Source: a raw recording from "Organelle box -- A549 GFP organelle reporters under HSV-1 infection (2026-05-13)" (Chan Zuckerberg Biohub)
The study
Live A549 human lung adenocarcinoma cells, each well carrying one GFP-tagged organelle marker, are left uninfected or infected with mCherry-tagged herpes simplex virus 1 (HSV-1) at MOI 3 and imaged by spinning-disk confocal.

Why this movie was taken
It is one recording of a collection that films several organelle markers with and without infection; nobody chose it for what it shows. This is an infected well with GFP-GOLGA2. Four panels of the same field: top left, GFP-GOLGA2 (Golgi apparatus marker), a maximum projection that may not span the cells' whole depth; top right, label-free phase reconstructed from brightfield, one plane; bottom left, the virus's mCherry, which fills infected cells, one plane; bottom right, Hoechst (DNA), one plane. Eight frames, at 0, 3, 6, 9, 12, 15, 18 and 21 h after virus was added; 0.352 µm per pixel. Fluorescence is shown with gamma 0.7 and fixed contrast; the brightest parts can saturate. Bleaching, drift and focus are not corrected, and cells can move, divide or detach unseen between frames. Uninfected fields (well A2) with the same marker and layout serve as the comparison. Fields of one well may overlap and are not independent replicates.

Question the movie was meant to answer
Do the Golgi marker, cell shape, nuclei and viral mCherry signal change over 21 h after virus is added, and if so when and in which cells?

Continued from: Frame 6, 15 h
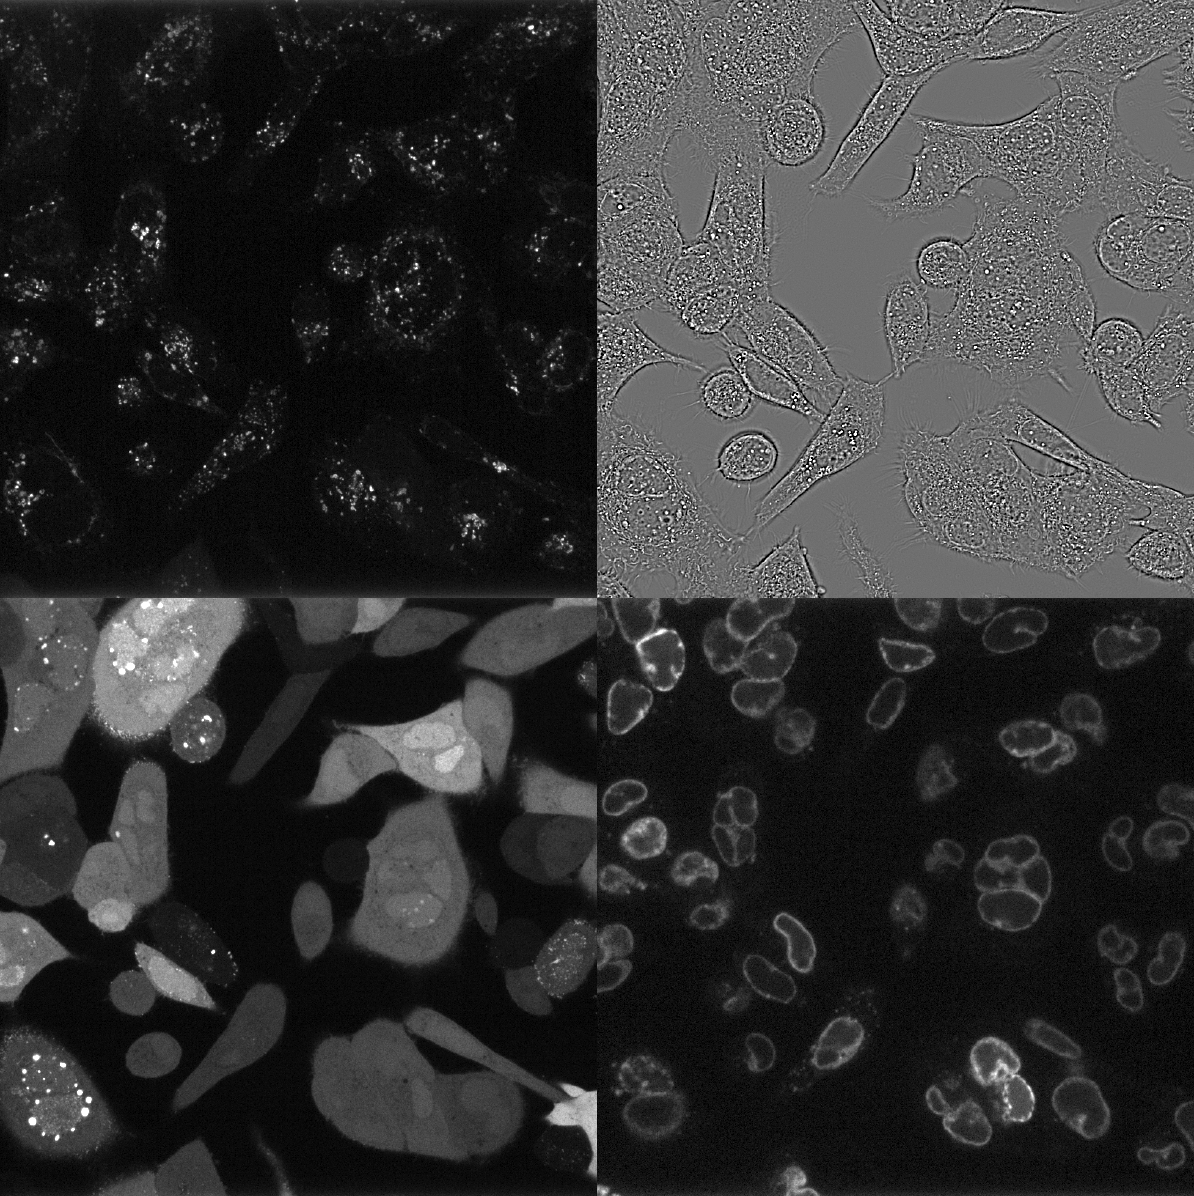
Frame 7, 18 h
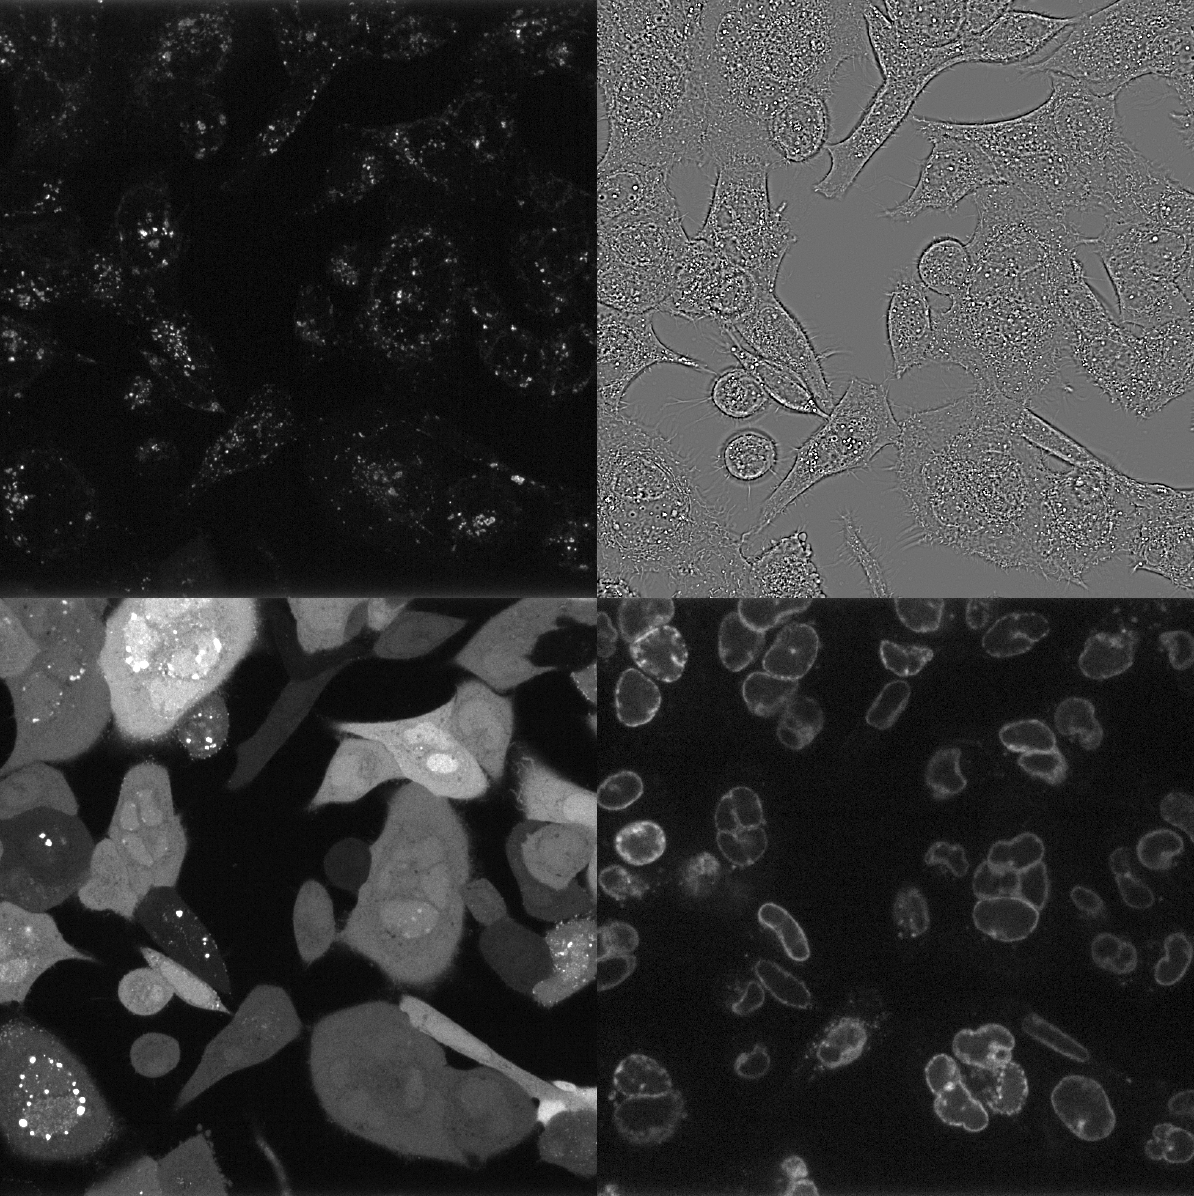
The infected cells are consolidating into larger, still-attached units rather than lysing. In the left-central group, the elongated cell, its rounded neighbour and the bright rounded cell had three distinct mCherry levels at 15 h. They now share nearly one level, the elongated cell having risen while signal dropped in the neighbour and where the bright cell lay. Mixing of their cytoplasms is the simplest reading, though the bright cell may also have left the imaged plane.

In the large lower group, four Hoechst-rimmed nuclei that were loosely spaced at 15 h have drawn into a tight rosette under even mCherry, strengthening the case for a syncytium; microtubule motors gather nuclei in other syncytia. The spindle cell alongside has doubled in brightness toward its bright neighbour, through a new fusion or its own late expression. Fusion is not universal: at the right, a bright rounded profile still lies sharply bounded against a dim one.

GFP-GOLGA2 is dimmer and more finely scattered, and the lower group's left cluster has loosened, while its right-hand cluster persists. Uninfected fields hardly dim over these three hours, so bleaching alone is an unlikely cause; continuing dispersal or reduced synthesis through viral host shutoff may contribute.

Rounded right-hand cells have flattened again, one previously near-dark and now weakly positive, so late infection does not prevent spreading.

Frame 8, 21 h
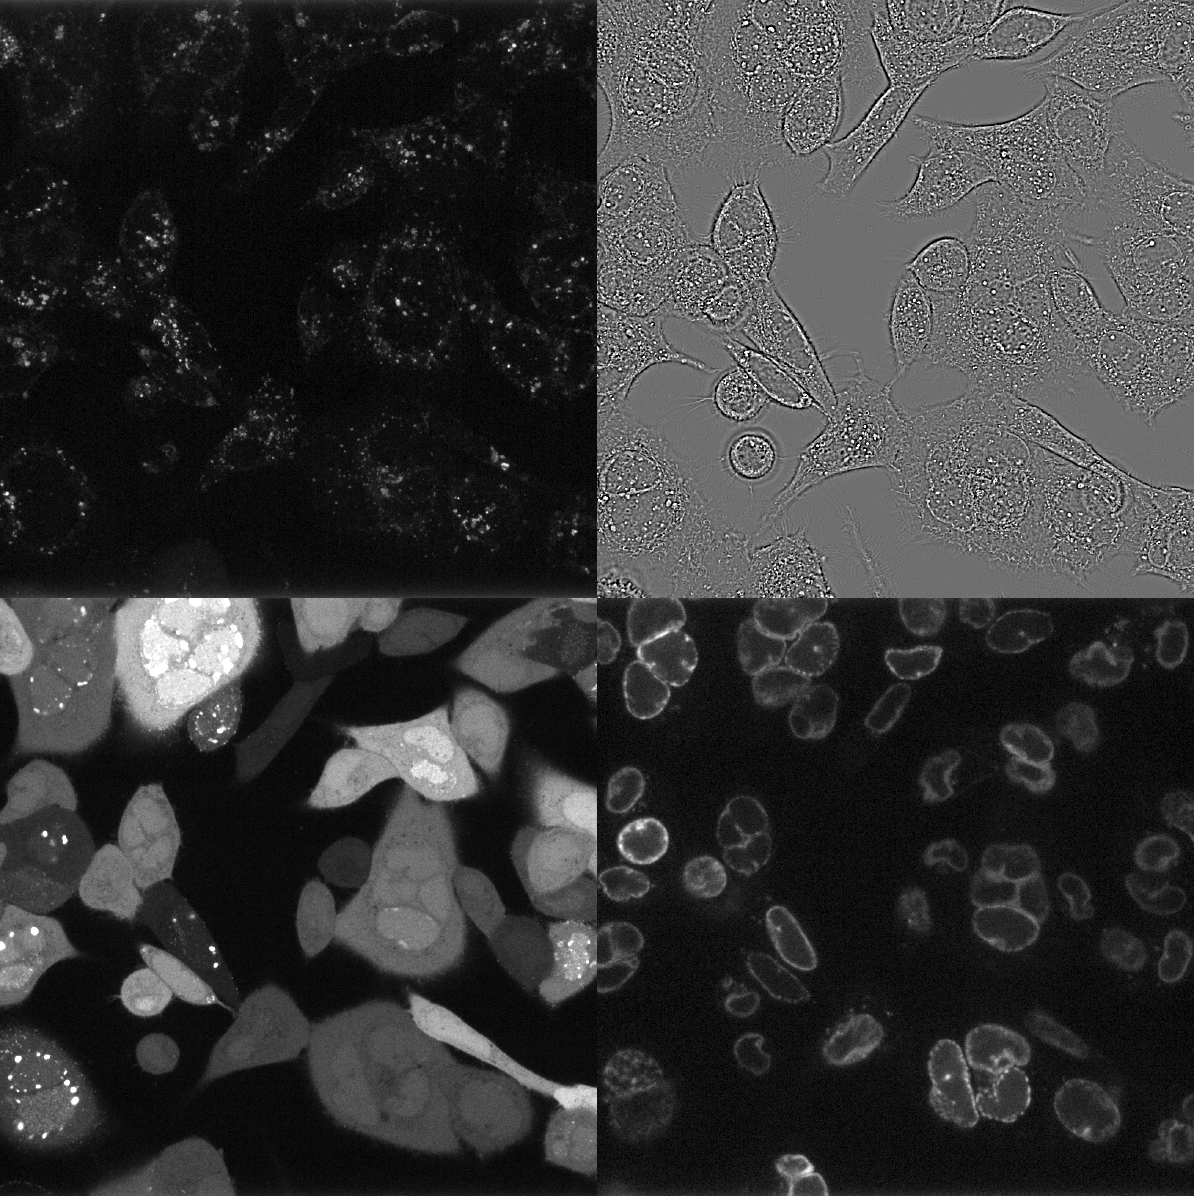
Late infection has nearly reached a plateau of reporter expression, while nearly all cells stay attached, so there is still little sign of lysis. Field-wide mCherry rises only about 5% after climbing by a third over the previous three hours. The gains are local: in the bright upper-left cell the closely packed nuclei, already brighter than their cytoplasm, intensify further beside enlarging foci, and the triangular cell's two bright nuclei remain enriched. Reporter retention in the nucleus, or a leakier envelope, could explain this. A nearly dark upper-right cell is now weakly positive, showing how asynchronous infection remains.

The lower syncytium's four-nucleus rosette now reads as three larger profiles, from rearrangement, overlap or possibly nuclear merging. The spindle cell remains sharply brighter than that syncytium, so those two have not mixed, and the cell at its right keeps its own nucleus behind a dark seam. The left-central group has drawn into two lobes but keeps nearly matched mCherry, as expected if it had already mixed.

GFP-GOLGA2 puncta still ring the central cell's nuclei and now lie more evenly around those of the lower-left cell, and the cluster in the lower group's right-hand cell is loosening. Total Golgi signal has not fallen clearly further, so its decline is uneven over time.

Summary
HSV-1 delivers its genome to the nucleus, makes viral proteins and remodels the cells that assemble new virus. At 0–3 h the A549 cells form a nearly confluent sheet without mCherry, and most hold a compact juxtanuclear GFP-GOLGA2 cluster. By 6 h two neighbouring cells express clear mCherry, and their chromatin forms a rim around a dark interior, probably because replication compartments push it outward, as followed in other infected cells from 6 h [PMC6832731]. The sheet has loosened, with many cells narrowing.

Expression covers more than a quarter of the field by 9 h and reaches most cells by 12 h, while chromatin-rimmed nuclei become common and Golgi clusters break into puncta. Between 12 and 15 h, mCherry evens out between two neighbours in the lower group, and between 15 and 18 h across a left-central group, which suggests that cells fused; the lower group's nuclei gather by 18 h. By 21 h expression is near a plateau, dispersed puncta are usual and mCherry is strong in several nuclei. Most cells remain attached, so widespread lysis is not seen.

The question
All four features change, and uninfected fields link the changes to infection. mCherry first appears at 6 h and is widespread by 12 h, but its level stays uneven to 21 h. Nuclear chromatin becomes rimmed from 6 h, including in a barely positive cell; the ratio of edge to centre roughly doubles by 12 h and stays nearly flat in two uninfected fields. Cells separate and narrow by 6 h, including mCherry-negative ones, and some later reflatten, while uninfected sheets keep spreading. Golgi dispersal is suggestive at 6 h, clear by 9–12 h and widespread by 21 h: typical Golgi objects shrink from about 29 to 5–6 µm², but keep their size in uninfected fields. It follows mCherry broadly, not strictly. Much of the overall GFP dimming also occurs without infection, so bleaching contributes to brightness but does not explain dispersal. One infected well and three-hour gaps limit how firmly the order is known.

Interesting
1. Fusion appears selective. The mCherry step between two lower cells disappears by 15 h and three levels in the left-central group converge by 18 h, yet the spindle cell stays distinct at 21 h. Viral glycoproteins could drive fusion where neighbours are competent. I am fairly confident of mixing, less of mechanism. Mix cells carrying different cytoplasmic dyes, add a membrane marker, and block gB or gH.

2. Golgi puncta ring the central cell's clustered nuclei from 15 h to 21 h. In HSV-1-infected fibroblasts, centrosome labelling is lost as the Golgi fragments, and microtubules bundle around the juxtanuclear region [PMC7948757], so the nuclei rather than one centrosome may organise the ring. The ring is clear, the cause a guess. Image tubulin and pericentrin, then depolymerise microtubules; a trans-Golgi marker would show whether whole stacks moved.

3. A few cells, especially the lower-left one, build bright mCherry foci, small at 6–9 h and larger from 12 h, while others stay diffuse. In the lower-left cell the foci come to ring both nuclei by 15 h. They could be virus-associated structures, reporter aggregates or lysosomal material. They are real cell-to-cell differences, but their identity is unknown. Stain capsids, glycoproteins, lamin and LAMP1, and compare with correlative electron microscopy.

